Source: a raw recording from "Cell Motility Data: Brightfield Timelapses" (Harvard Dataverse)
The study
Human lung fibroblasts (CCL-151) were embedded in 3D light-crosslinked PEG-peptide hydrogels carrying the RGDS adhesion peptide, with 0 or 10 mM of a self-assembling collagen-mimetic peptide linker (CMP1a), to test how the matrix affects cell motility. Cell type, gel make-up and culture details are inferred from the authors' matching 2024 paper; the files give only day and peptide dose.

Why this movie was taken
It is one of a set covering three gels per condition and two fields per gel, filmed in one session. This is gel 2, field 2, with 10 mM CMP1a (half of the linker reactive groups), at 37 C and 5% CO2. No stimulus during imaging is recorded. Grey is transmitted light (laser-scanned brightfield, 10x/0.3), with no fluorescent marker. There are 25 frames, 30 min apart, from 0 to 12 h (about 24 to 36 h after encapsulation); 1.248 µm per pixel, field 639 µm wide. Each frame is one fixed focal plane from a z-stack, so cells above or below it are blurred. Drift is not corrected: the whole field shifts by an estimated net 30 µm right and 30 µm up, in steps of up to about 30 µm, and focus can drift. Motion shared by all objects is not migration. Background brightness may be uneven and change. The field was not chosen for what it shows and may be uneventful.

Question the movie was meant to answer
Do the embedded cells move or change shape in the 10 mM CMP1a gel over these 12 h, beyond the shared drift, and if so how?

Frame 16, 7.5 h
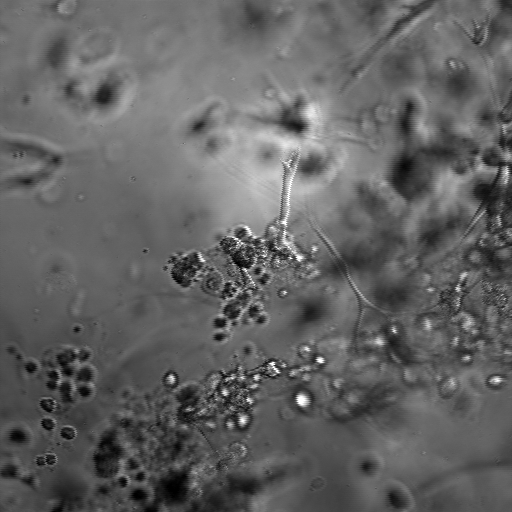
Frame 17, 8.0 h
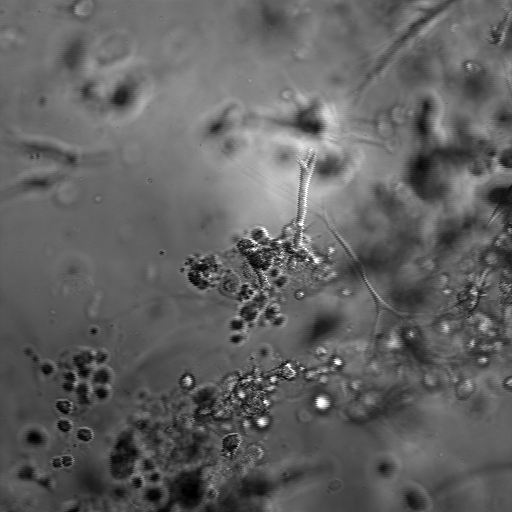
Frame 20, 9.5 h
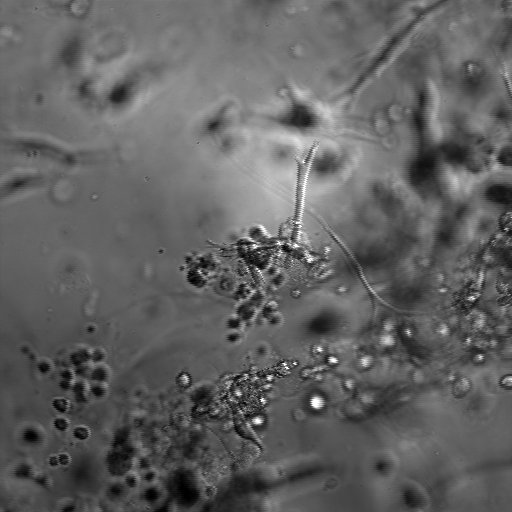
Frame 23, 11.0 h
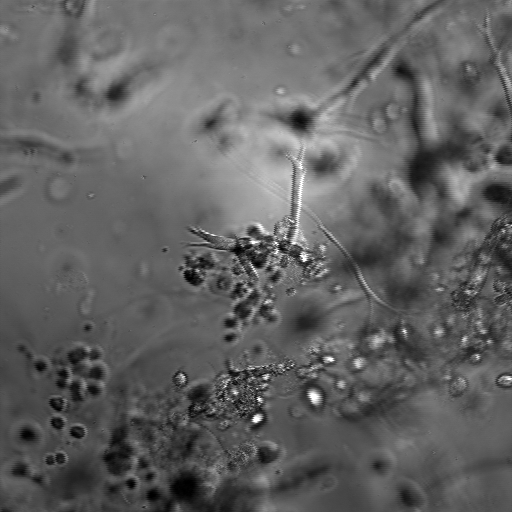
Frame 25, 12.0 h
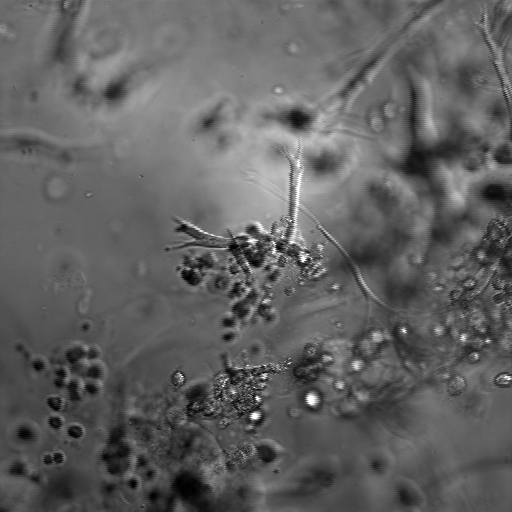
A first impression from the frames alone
The clump's 'new' live cell may be the other end of the slender cell, which would be repolarising through the clump. Seen: the slender cell lost about 75 µm of its outer process by 3.5 h, and its stub then stayed nearly constant in length. From about 8.5-9.0 h a dark, sharply focused body becomes distinct inside the clump. By 9.5 h a dark band appears to run from near the stub's base across the clump to the emerging arms, which have the same focus and thickness as the stub. Inference: the earlier notes count two cells, but one L-shaped bipolar cell fits too. It would hold a stalled process at one end and build a new front at the other, reviving the reversal idea dropped at 4.5 h. It would also weaken the claim that a separate cell survived among the debris. Debris hides the join, so two adjoining cells remain equally possible.

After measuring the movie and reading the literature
Debris clump grows new arms; cell count unresolved
In one movie, a clump of cell debris with a living process on its north side grew new arms on its west side, but the older process had regrown rather than stalled and the single image plane cannot show whether both belong to one cell.

First, what is missing. The claim that the older north process and the new western arms are two ends of one repolarising fibroblast needs a cell outline, a nucleus count or neighbouring planes; none exists in these files. The one continuity test I could run, a darkest-path search between the two bases, ranked the link as dark at 8-10 h but also before any arm existed, and found only 2 of 9 links in a cell that is plainly single. It says nothing either way. Everything below is one clump in one movie.

Seen: in a frame fixed to the debris, the north process loses its outer part between 3.0 and 3.5 h, and western arms emerge at 9.0 h, reaching about 70 um by 12 h in sharp focus. A dark band points between them at 9-10 h.

Corrected: the stub did not stay constant. It forked and regrew from 46 um at 3.5 h to about 100 um at 9 h, then held that length. The dark body was present from the start and darkened smoothly while nearby debris lost half its fine texture by defocus, so part of its emergence is optical. Its dark centroid did not shift west from 3 to 12 h, although this measure includes debris.

Further details, by eye, complicate an L-shaped single cell: an apparent southward continuation of the slender process at 0-3 h, an earlier western process at 3.5-5.5 h, and a stout rod crossing the arm base.

Against my preferred reading: no boundary is visible; the band and shared focus fit one cell; and eye-read north steps oppose western steps over 9-12 h (r = -0.66, six steps), although automated steps do not (+0.06) and both ends grew together at 3.5-6 h.

My judgement is two or more adjoining cells about 50%, one multi-armed cell about 40%, true reversal about 10%. Both main readings have a clear example: each in 1 of 5 other movies. No reversal was noticed in the five, without systematic tracking.

Taking a single plane from the stack cannot explain the stepwise arm growth, but it can hide or create joins and sharpen a body, and may exaggerate the north loss.

The source paper could not be opened. The nearest paper opened, PMC2764386, reports fibroblasts in 3D collagen continuously retracting protrusions while forming new ones, rarely migrating. Only the debris setting and a single instance of timing remain beyond it. The behaviour is ordinary; the cause, any coupling between the two sides, and the number of cells are untested.

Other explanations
(1) One multipolar cell with its body in the clump and several arms, about 40%. For: visible band, shared focus; outer north loss (3.0-3.5 h) coincides with the first western process (3.5 h) and the north plateau (about 9 h) with the second; a stellate cell does this openly in 1 of 5 other movies. Against: the apparent southward continuation, and early growth of both ends together (step r +0.83 automated, +0.43 by eye, n = 5, 3.5-6 h). (2) One bipolar cell reversing through the clump, as proposed, about 10%. For: the -0.66 above. Against: north regrowth of about 60 um by eye after the loss, no net shortening to 12 h, no westward shift of the dark centroid from 3 to 12 h; a stalled rather than withdrawn old end is not excluded. (3) Single-plane excerpting and focus drift: cannot by themselves produce the stepwise, sharp arm advance, but probably add to the body's growing clarity, and could hide or create apparent joins, and could make part of the abrupt north loss (the outer shaft is faint and crosses a blurred object). (4) The 3.5-5.5 h thin process is a trailing fibre of the blurred cell passing at 3-4 h: possible; forking and re-extension at 5.0-5.5 h favours an active process.

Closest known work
Nearest: PMC2764386 (opened): fibroblasts in 3D collagen, 'Existing protrusions were continuously retracted, whilst new processes formed', migration rare. Same: process loss and new growth on the spot over hours. Differs: ocular cells, collagen, and nothing on debris in the passages read. Left as new: only the debris setting and one instance of timing. PMC3857815 (opened): human dermal fibroblasts in degradable PEG gels are elongated and multipolar; same cell class and gel class, but interacting cells excluded from tracking. PMC7153896 (opened): cells on 2D microlanes depolarise and repolarise at the opposite end; same as the proposed reversal, but MDA-MB-231 on 2D stripes, with compaction not detected here. PMC13306593 (opened): related CMP gels, nothing on this in the passages read. PMC13279283 (search abstract only): Rac/Rho coupling between opposite poles.

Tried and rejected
Darkest-path continuity test: arm base to stub base ranked cheaper than 93-98% of random links at 8-10 h but similarly at 5-6.5 h and 1-2 h, before arms existed, and 81-87% at 10.5 and 12 h. Positive control on a visible single stellate cell failed: 2 of 9 arm-to-arm links in the cheapest 10% (the first control, in a check, had misplaced endpoints and is void). The test is therefore uninformative in either direction and dropped. Anticorrelation of lengths: automated, frames 16-18 excluded as contaminated, 8-25: length r +0.34 (n=15), step +0.25; 19-25: length -0.40 (n=7), step +0.06. By eye 8-25: length +0.28 (n=18), step -0.37; 19-25: length +0.05, step -0.66 (n=6). An earlier -0.63 included a contaminated frame. Signs disagree between methods and n is small, so neither coupling nor independence is shown. Thresholds 4.5 and 8 picked up background. Automated north length is unreliable before 3.5 h. Shaft width changed by one pixel only.

